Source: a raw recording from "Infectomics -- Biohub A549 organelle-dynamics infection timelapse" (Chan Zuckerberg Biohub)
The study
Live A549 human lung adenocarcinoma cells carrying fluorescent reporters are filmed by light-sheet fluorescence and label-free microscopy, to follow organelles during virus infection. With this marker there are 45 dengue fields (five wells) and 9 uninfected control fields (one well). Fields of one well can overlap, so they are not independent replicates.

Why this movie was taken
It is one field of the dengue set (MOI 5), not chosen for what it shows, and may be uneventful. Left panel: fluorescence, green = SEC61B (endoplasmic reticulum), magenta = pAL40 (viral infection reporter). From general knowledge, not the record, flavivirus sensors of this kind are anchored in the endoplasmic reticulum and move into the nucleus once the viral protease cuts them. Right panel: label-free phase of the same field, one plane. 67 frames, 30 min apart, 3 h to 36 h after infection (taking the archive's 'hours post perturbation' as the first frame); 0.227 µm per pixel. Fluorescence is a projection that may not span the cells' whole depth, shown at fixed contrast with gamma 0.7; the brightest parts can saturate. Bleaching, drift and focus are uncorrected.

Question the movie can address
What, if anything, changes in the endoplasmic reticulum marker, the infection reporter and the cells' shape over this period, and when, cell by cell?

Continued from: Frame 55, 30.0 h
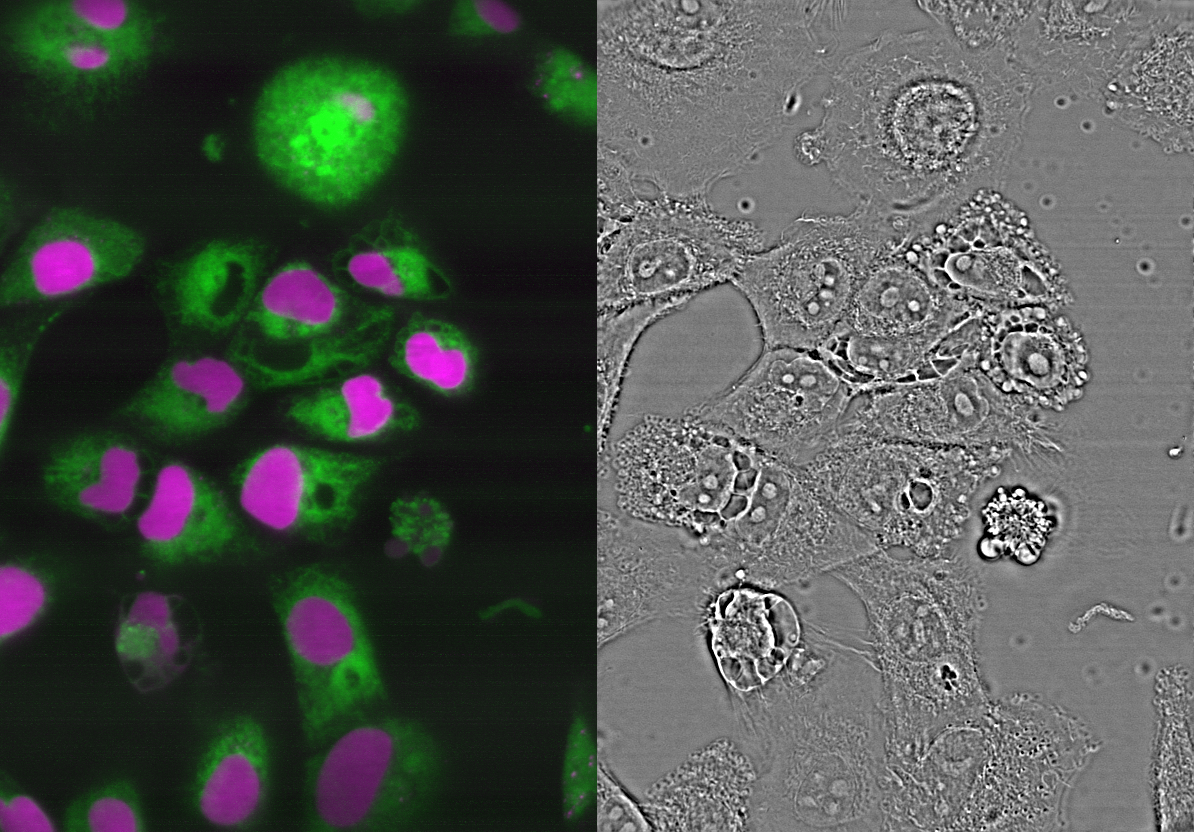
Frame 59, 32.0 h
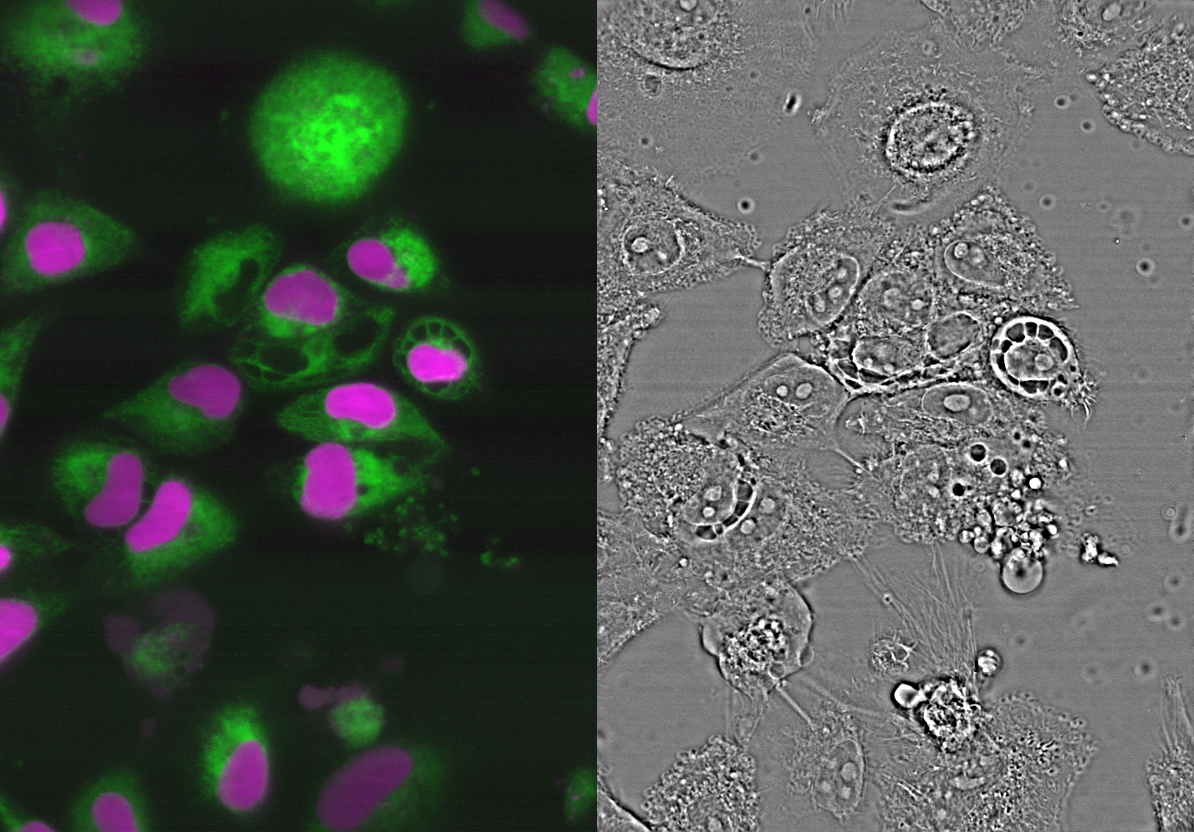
A third cell dies, and it is the sister of the first: the elongated cell below the cluster and the right-hand cell were the two daughters of the second division at 7.0 h. They switched within about an hour of each other near 10 h and now collapse within two hours of each other, which would fit a shared dose or course of infection, although one pair proves nothing. The cell is flat at 31.0 h; by 31.5 h it has torn into a blebbing body, leaving retraction fibres. By 32.0 h SEC61B is a compact clump and weak pAL40 lies in separate buds, which resembles apoptosis. The first such corpse scatters into SEC61B-bearing vesicles, while the lower-left cell spreads as a pale ghost of faint, diffuse pAL40, supporting membrane failure.

Vacuolation does not predict death directly. The far-right cell contracts as SEC61B-edged compartments ring its nucleus by 32.0 h, whereas the upper-right cell loses most of its compartments and flattens again. The central switched cell's notched nucleus also becomes smooth by 31.0 h.

In the SEC61B-bright cell above the cluster, nuclear pAL40 disappears but phase retains a nuclear outline; ER cover or depth is likely, leakage possible.

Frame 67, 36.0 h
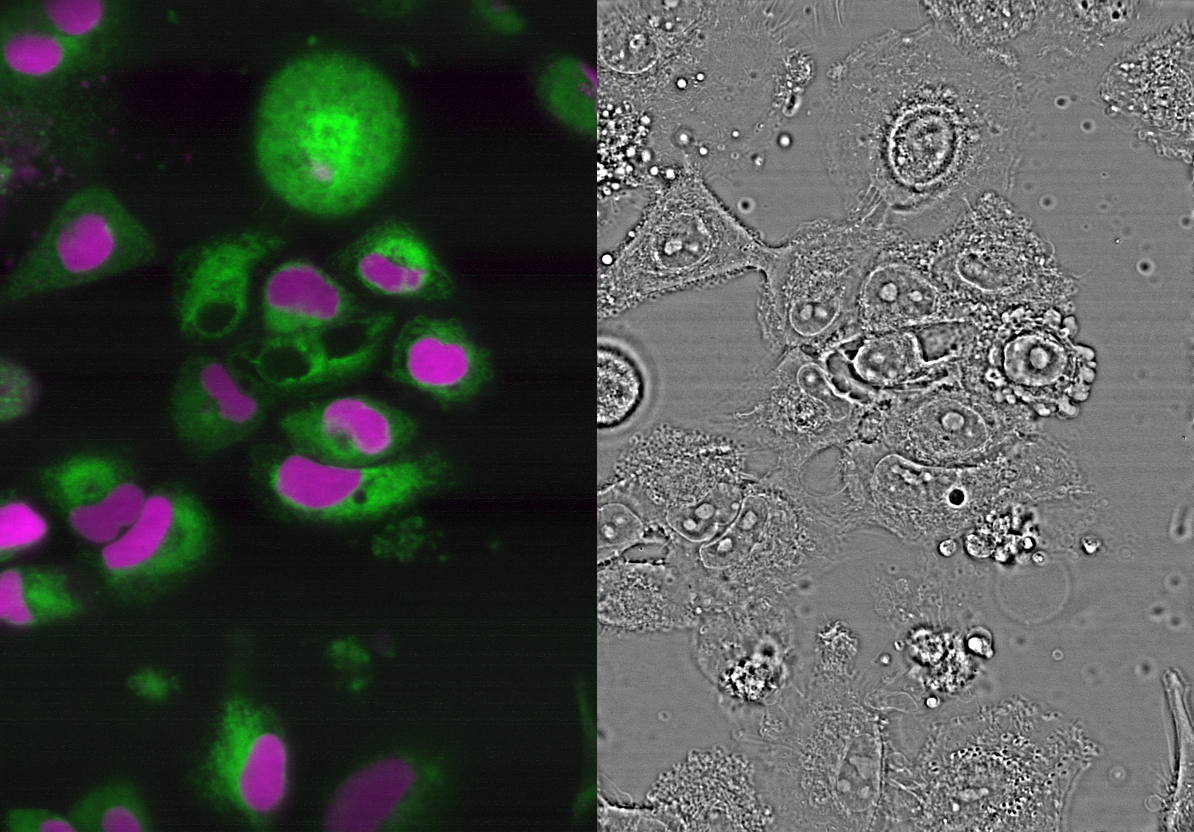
Cell death reaches further cells, yet vacuolation can still resolve or simply persist, so swollen compartments alone do not predict it. The far-right cell loses its ring of SEC61B-edged compartments by 33.5 h; at 36.0 h it is still blebbing, but with a broad, strongly pAL40-positive nucleus. One low-pAL40 sister, in contrast, stays full of dark compartments to 36.0 h without dying. A left-edge cell rounds by 33.5 h and stays round and smooth, its weak pAL40 spread through the whole cell. That persistence is longer than any mitosis seen earlier here, but it keeps about three quarters of its pAL40 and regains SEC61B signal, unlike the leaking ghost; mitotic arrest or slow swelling fits better than membrane failure. Just above it, a granular corpse with scattered weak pAL40 appears by 35.0 h, resembling apoptosis. The lower-left ghost loses its remaining diffuse pAL40 by 34.0 h, consistent with a soluble fragment escaping.

Perinuclear ER still shapes nuclei: the lobed cell's nucleus bends and narrows, and a central one notches by 35.5 h. A faint pAL40 patch returns in the SEC61B-bright upper cell, weakly favouring ER cover over leakage.

At 36 h most cells have switched, whereas the compact low-pAL40 sisters remain uninformative. Sensor cleavage clearly precedes death in several cells, but this field alone cannot prove that dengue caused the ER changes or death.

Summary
In other work, dengue translates, cuts and replicates its products at the ER. If pAL40 is an ER-anchored sensor, viral protease should release its fluorescent part into the nucleus. At 3 h most nuclei hold only baseline pAL40, while the cells crawl and divide; some already carry dense SEC61B masses against indented nuclei. The elongated cluster cell's nucleus brightens from about 6–7 h and the bottom cell's by 8.5 h; both have lost pAL40 over the ER by 10.5 h. Many cells follow at different times, mainly between 10 and 17 h. Switched cells still divide: freed pAL40 fills mitotic cells, then returns to daughter nuclei, probably by import. Nine divisions occur between 5 and 17 h; none is seen to complete afterwards. From 21.5 h, cells develop SEC61B-edged compartments; some recover, others stay vacuolated. Deaths begin at 29.5–30 h: some cells collapse into blebbing corpses resembling apoptosis, while one loses pAL40 diffusely, suggesting membrane failure. At 36 h, many switched cells survive with intact nuclei.

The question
The movie answers partly. It shows the reporter's timing clearly: nuclear pAL40 is low at 3.0 h, convincingly raised in two cells by 8.5–10.5 h, close to the 8 h onset published for a similar sensor (PMC9640912), and raised in most cells by 17.0 h. The second pair's daughters switch too, faintly, because they make little sensor; only the compact low-pAL40 sisters cannot be scored. Cell-shape changes come later: compartments from 21.5 h, deaths at 29.5–36 h. In two uninfected fields, nuclei gain no comparable pAL40, no such compartments or clear deaths appear, and divisions continue to 36 h, while a dengue field from another well also switches, vacuolates and loses cells. That favours infection as the cause, and dengue lowers cell-cycle proteins in A549 cells (PMC3966871). The controls come from one well, however, and rounded, possibly dividing cells persist after 20 h in that other dengue field, so arrest is not general. Perinuclear ER masses are not diagnostic: they occur here before switching and in uninfected cells.

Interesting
1. Sisters behave alike. Sensor-positive cells complete mitosis (11.0–12.5 h and 14.5–17.0 h), two likely sisters switch together from 13.5 h, and the second division's daughters switch near 10 h and collapse at 29.5 and 31.5 h. Division could pass one infection to both daughters. I am confident of the divisions and timing but unsure about inheritance; lineage tracking with viral RNA imaging, compared with unrelated neighbours, would test it.

2. Large SEC61B-edged compartments can resolve: the uppermost switched cell recovers by 25.5 h and the far-right ring disappears by 33.5 h. Cells may restore membrane or fluid balance, so vacuolation need not commit them to death. Recovery is clear, but the compartments' origin is not. An ER-lumen marker, a fluid-phase dye and electron microscopy would separate swollen ER from endocytic vacuoles.

3. Divisions stop in this field after 17 h, once most cells have switched, although space remains. Infection may block entry into mitosis, or the recently divided cells may simply not have been due again before many sickened. The absence is clear, its cause uncertain; a cell-cycle reporter beside the sensor, scored across wells against uninfected cells, would test it.

